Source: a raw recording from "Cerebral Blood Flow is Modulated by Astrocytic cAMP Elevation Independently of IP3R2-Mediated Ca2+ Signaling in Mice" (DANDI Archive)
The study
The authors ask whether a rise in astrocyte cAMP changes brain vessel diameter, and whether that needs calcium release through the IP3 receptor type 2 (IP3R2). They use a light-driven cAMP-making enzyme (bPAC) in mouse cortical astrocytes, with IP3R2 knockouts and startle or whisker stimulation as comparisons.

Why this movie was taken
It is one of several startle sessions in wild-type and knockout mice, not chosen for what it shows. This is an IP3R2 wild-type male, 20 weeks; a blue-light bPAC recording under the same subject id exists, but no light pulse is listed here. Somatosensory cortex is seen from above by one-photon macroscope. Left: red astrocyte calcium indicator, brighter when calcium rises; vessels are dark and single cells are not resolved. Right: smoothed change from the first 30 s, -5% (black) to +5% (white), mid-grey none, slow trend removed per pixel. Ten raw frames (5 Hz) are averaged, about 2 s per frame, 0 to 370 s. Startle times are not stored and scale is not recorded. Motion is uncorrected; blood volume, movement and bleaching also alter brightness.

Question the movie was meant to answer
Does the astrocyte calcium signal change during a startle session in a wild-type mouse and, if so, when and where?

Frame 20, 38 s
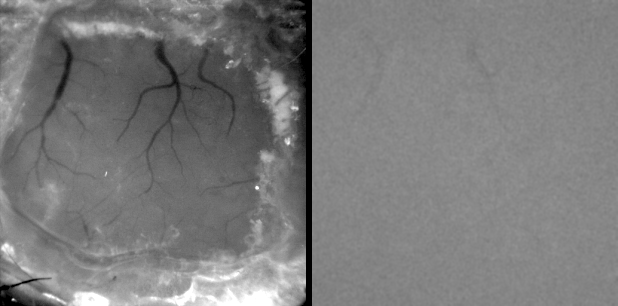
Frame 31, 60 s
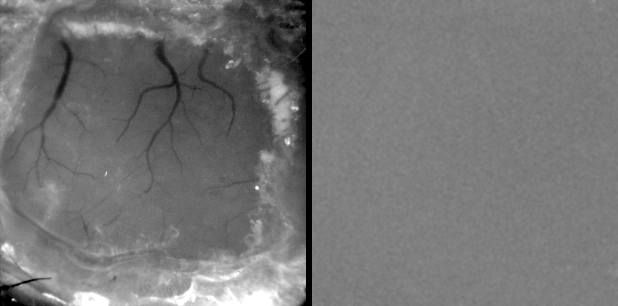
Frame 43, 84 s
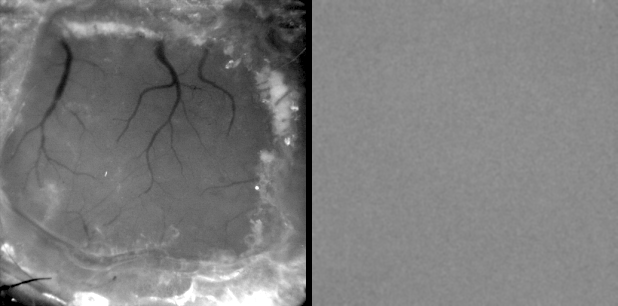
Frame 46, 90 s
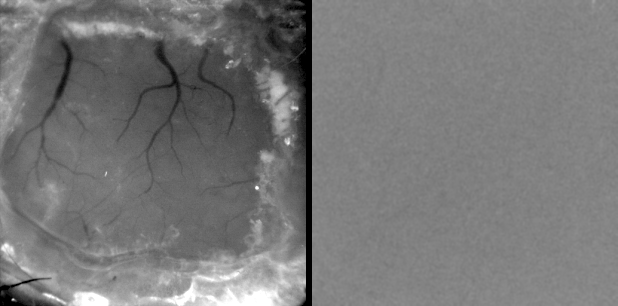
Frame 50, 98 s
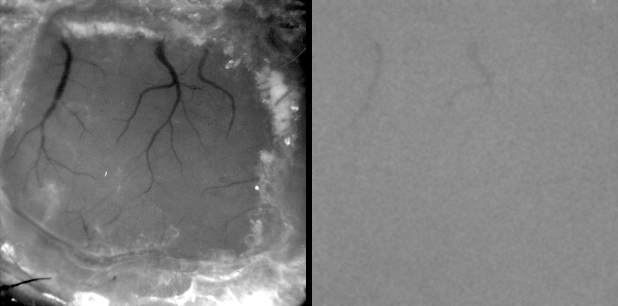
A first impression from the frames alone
Cortex gives the same two-part response every 60 s: step, dip 2 s later, then a plateau of several seconds. Frames show steps of about 0.3-0.7% at 38, 98, 158, 218 and 278 s, each followed by a dip at +2 s and a plateau to about +12 s. The even spacing makes a timed startle the likely cause (inference; times are not stored). A fast component and a slower one may be separated by a short pulse of absorbing blood. The plateau is the better candidate for astrocyte calcium, because noradrenaline acting through IP3R2 usually works over seconds. The notes record similar steps in knockout sessions, so the step cannot require IP3R2.

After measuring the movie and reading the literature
Startle-timed cortical brightening also occurs without IP3R2
Every 60 seconds the imaged cortex brightens by less than 1%, dips as its large vessels darken, and brightens again for about ten seconds; two mice lacking the calcium channel IP3R2 do much the same, so the late brightening cannot be read as a clean astrocyte calcium signal.

What is untested comes first. There is no stimulus log, haemoglobin channel, calcium-insensitive control or 5 Hz trace, so causes below are inferred.

The wild-type cortex brightens on a 60-s clock. In 5 of 5 claimed events brightness steps up by 0.34-0.72%, falls about 2 s later, and stays 0.29-0.47% above baseline from +4 to +12 s. A sixth slot at 338 s is weak. No other 60-s phase does as well. The undetrended left panel shows the same 5 of 5, with a smaller plateau of 0.14-0.30%, so processing did not create it. Image shift is negligible.

The clock is shared by 4 of 5 startle movies: 2 of 3 wild types and 2 of 2 knockouts; WT73 hardly responds. A programmed stimulus is the only reasonable reading.

The dip is probably, not certainly, blood. Large dark vessels darken by 0.17% relative to nearby tissue at +2 s, visible in frames 111 and 141. Across 30 events dip depth and vessel darkening correlate (rho 0.57, 0 of 3000 random-time draws as high); within movies the link is weaker (0.36, p 0.02 to 0.05). Against this, the dip is equally deep far from visible vessels, reaches bone, and is significant in only 3 of 5 movies, WT575 and both knockouts.

The plateau's proposed cause is not supported. Knockout plateaus average 0.28 and 0.45%, wild types 0.38, 0.36 and 0.09%. Events are positive in 11 of 12 and 17 of 18 cases detrended, but in 8 of 12 and 12 of 18 undetrended. In these two knockouts, then, a plateau forms without IP3R2; a partial contribution in wild types cannot be excluded. The plateau map resembles ordinary frame-to-frame fluctuations, which peak along thin, dark branching lines resembling arteries. These lines brighten slightly more than their surroundings at step and plateau, favouring a vascular contribution; yet most signal is diffuse and WT83's plateau is relatively weak on those lines. IP3R2-independent calcium remains possible.

The nearest paper opened, PMC12293227, reports calcium events persisting in knockout astrocytes. Startle calcium (PMC6981284) and haemoglobin contamination of widefield fluorescence (PMC11177117) are also known. What remains new is only the startle-locked shape with its vessel-linked notch. The source paper was unavailable.

Verdict: observation confirmed; timed stimulus supported; blood notch likely; plateau as IP3R2 calcium not supported. A reflectance channel or calcium-insensitive red protein, at 5 Hz with the log, would decide.

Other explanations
1. IP3R2/noradrenaline astrocyte calcium makes the plateau (reader). For: lasts seconds; startle calcium in astrocytes is known (PMC6981284). Against: mean plateau 0.28 and 0.45% in 2 of 2 knockouts versus 0.38, 0.36 and 0.09% in wild types; plateau map resembles ordinary frame-to-frame fluctuations (r 0.85-0.87 in the 2 responding wild types, 0.79-0.85 in knockouts). Three against two mice cannot exclude a partial contribution. 0.07.
2. Haemodynamic change (volume or oxygenation) makes step and plateau. For: in 4 of 4 movies mapped, the global fluctuation peaks along thin branching lines darker than their surroundings; their excess is positive at step and plateau in the 4 responding movies (z 2.4-4.7 and 2.8-4.1). Against: most signal is diffuse; the excess is smaller than the noise ratio predicts (partly selection); in WT83 the plateau residual is lowest on that tree; large vessels brighten with parenchyma during the plateau rather than showing their own change. 0.55 for plateau.
3. IP3R2-independent calcium, including indicator outside astrocytes. For: step within one 2-s bin; residual knockout calcium is published. Against: follows bone and vessel-tree footprint. 0.38 for plateau.
4. Lamp flicker or light leak. Shared noise with bone is a point for flicker; cortical shape, vessel tree, phase-locking and absence in WT73 are against. 0.03.
5. Movement. Shift 0.025 px or less; defocus untested. 0.05.
6. Chance phase. Rejected.

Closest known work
Nearest: PMC12293227 (opened, passages): small calcium events persist in Itpr2 knockout astrocytes of vS1, and astrocytes are still modulated by behaviour; cites Srinivasan 2015 on startle in these knockouts (PMC4429056 attempted, not in collection, unread). Same: signal without IP3R2. Differs: two-photon, cell-resolved, no vessel-linked dip. Left as new: only the startle-locked, cortex-wide shape with a vessel-linked notch in some sessions.
PMC6981284 (opened, passages): air puff gives large astrocyte calcium rises (F/F0 162%). Differs: two-photon, 10 s puffs, auditory cortex, far larger signal.
PMC11177117 (opened, passages): widefield red calcium imaging with haemoglobin measurement; air-puff trials show a broad haemodynamic peak and undershoot, and absorption contaminates fluorescence. Same: confound. Differs: correction channels; no IP3R2 test.
PMC4804173 (opened, passages): transcranial imaging of astrocyte surges under tDCS, absent in IP3R2 knockouts. Opposite genotype dependence; different stimulus.
PMC10352318 (opened, passages): arousal lowers cortical blood volume within seconds; neonatal mice.
PMC3681769 (abstract only): whisker-evoked blood flow is similar in IP3R2 knockouts.

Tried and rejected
Chance periodicity (random series and 30-phase scan); image shift; light leak (spatial pattern; no response in WT73). Detrending/smoothing as the cause: the undetrended left panel still shows step and plateau in 5 of 5 claimed events, though the KO88 first event is negative throughout (-0.48 to -0.77%) and WT73 plateaus are positive in 1 of 6. Averaging to 2 s cannot create 60-s locking but hides true onset, step width and dip shape. Bone is not a clean reference (half amplitude). Removing the global noise component leaves vessel-shaped step residuals in WT575 and WT73, with no common focal plateau. Spontaneous jumps too few (3-15 per movie) for firm comparison; after them the signal is +0.17% at +2 s in WT575, a shallower fall than after events. Arterial mask ratio is inflated by selection, so not used as evidence. Search budget ended at a check.

